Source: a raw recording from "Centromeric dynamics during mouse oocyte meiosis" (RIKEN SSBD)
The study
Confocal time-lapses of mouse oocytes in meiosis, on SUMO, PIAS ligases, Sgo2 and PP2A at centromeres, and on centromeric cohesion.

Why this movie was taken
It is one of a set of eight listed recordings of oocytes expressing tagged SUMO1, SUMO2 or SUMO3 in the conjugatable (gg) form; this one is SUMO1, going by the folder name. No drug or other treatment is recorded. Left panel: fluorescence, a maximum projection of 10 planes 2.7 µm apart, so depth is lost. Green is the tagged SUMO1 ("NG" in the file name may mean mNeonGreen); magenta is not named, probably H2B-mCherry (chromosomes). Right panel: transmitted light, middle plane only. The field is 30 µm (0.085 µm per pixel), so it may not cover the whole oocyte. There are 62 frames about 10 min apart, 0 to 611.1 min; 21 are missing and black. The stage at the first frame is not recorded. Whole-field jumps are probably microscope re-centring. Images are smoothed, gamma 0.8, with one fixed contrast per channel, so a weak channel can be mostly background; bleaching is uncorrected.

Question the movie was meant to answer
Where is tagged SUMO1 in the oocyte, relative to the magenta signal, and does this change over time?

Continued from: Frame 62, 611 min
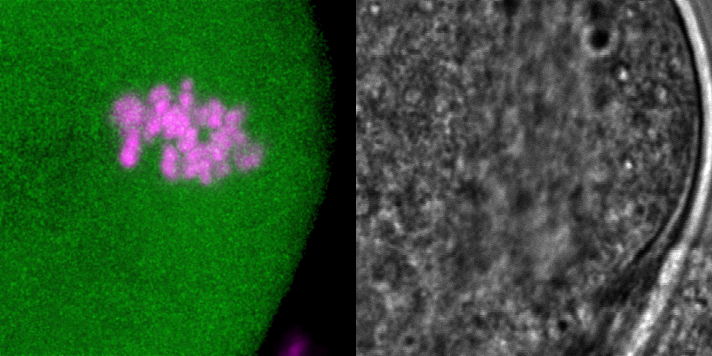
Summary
A mouse oocyte leaves prophase arrest, condenses its bivalents, attaches them to a spindle, and separates homologues while centromeric cohesion keeps sister chromatids paired. At 0 min the germinal vesicle was intact, and SUMO1 marked its chromatin and rim. By 20 min the envelope had broken down and SUMO1 had largely left the chromosomes. Bivalents individualised by about 60 min. From 150–170 min many stretched in parallel, probably under bipolar tension. Until 401 min they stayed joined in a group that looked by turns narrower and looser; modest tilting of the spindle could produce much of this, so real loss of alignment is not established. Anaphase I was not recorded, but total H2B in view halved between 401 and 441 min with no loss of brightness, so it almost certainly fell there, about 6.5–7 h after envelope breakdown. The remaining set packed together at 451 min, and by 561 min H2B lay over a polar-body-like cell. The oocyte's chromosomes, some two-lobed like paired sisters, spread and then partly congressed by 611 min, probably in prometaphase II. The spindle, cohesin, Sgo2 and PP2A were not labelled, so their roles here come from other work.

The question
The movie answers partly. Before envelope breakdown, SUMO1 overlaps the H2B-like signal around the nucleolus and at the nuclear periphery, and lines the envelope (0 min). By 20 min most of this overlap is gone. Afterwards SUMO1 lies mainly off the chromosomes, in patches and bodies (120, 230 min), in a cortical body after division (491–571 min) and in cytoplasmic haze (441, 611 min). From 40 min on it is no brighter over the chromosomes than around them, and bright spots are not consistently commoner there. The change over time is therefore clear, but centromeric SUMO1 is not excluded: there is no centromere marker, projection creates chance overlaps, conjugated and free SUMO1 look alike, weak foci may be hidden, and anaphase I fell in missing frames.

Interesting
1. *SUMO1 bodies during prometaphase, some hollow.* Faint arcs about the size of the lost envelope (60–90 min) became clumps and then round bodies or shells (120–240 min), and then disappeared. Round or hollow bodies also appear in three other SUMO1 oocytes of the set, but were not seen in the one SUMO2 oocyte examined. Envelope remnants carrying SUMO1-RanGAP1 are the leading guess; condensates or overexpression aggregates remain possible. Test with RanGAP1, nucleoporin and pericentrin staining, endogenous SUMO1, and a non-conjugatable mutant.

2. *A bright cortical SUMO1 body after anaphase I.* It appeared by 481 min, formed a shell about 5.5 µm across by 561 min and was gone by 591 min. Similar bodies near the polar body occur in two other SUMO1 oocytes and the SUMO2 oocyte. It may be the meiotic midbody or its remnant [PMC10654508], with moderate confidence because it lies off the line between the two chromosome sets. Test with tubulin and centralspindlin markers and full-depth imaging.

3. *Cytoplasmic SUMO1 falls, then rises.* Haze fades from about 150 to 370 min while H2B holds steady, then brightens strongly after 401 min to the end; the late rise recurs in two other SUMO1 oocytes. Steady synthesis of the tagged protein alone would not predict the early fall. A cell-cycle effect is possible, but confidence is low: the view also moved toward the surface, where less light is lost. Measure whole-oocyte intensity with a co-expressed reference protein, and separate free from conjugated SUMO1 by immunoblot.

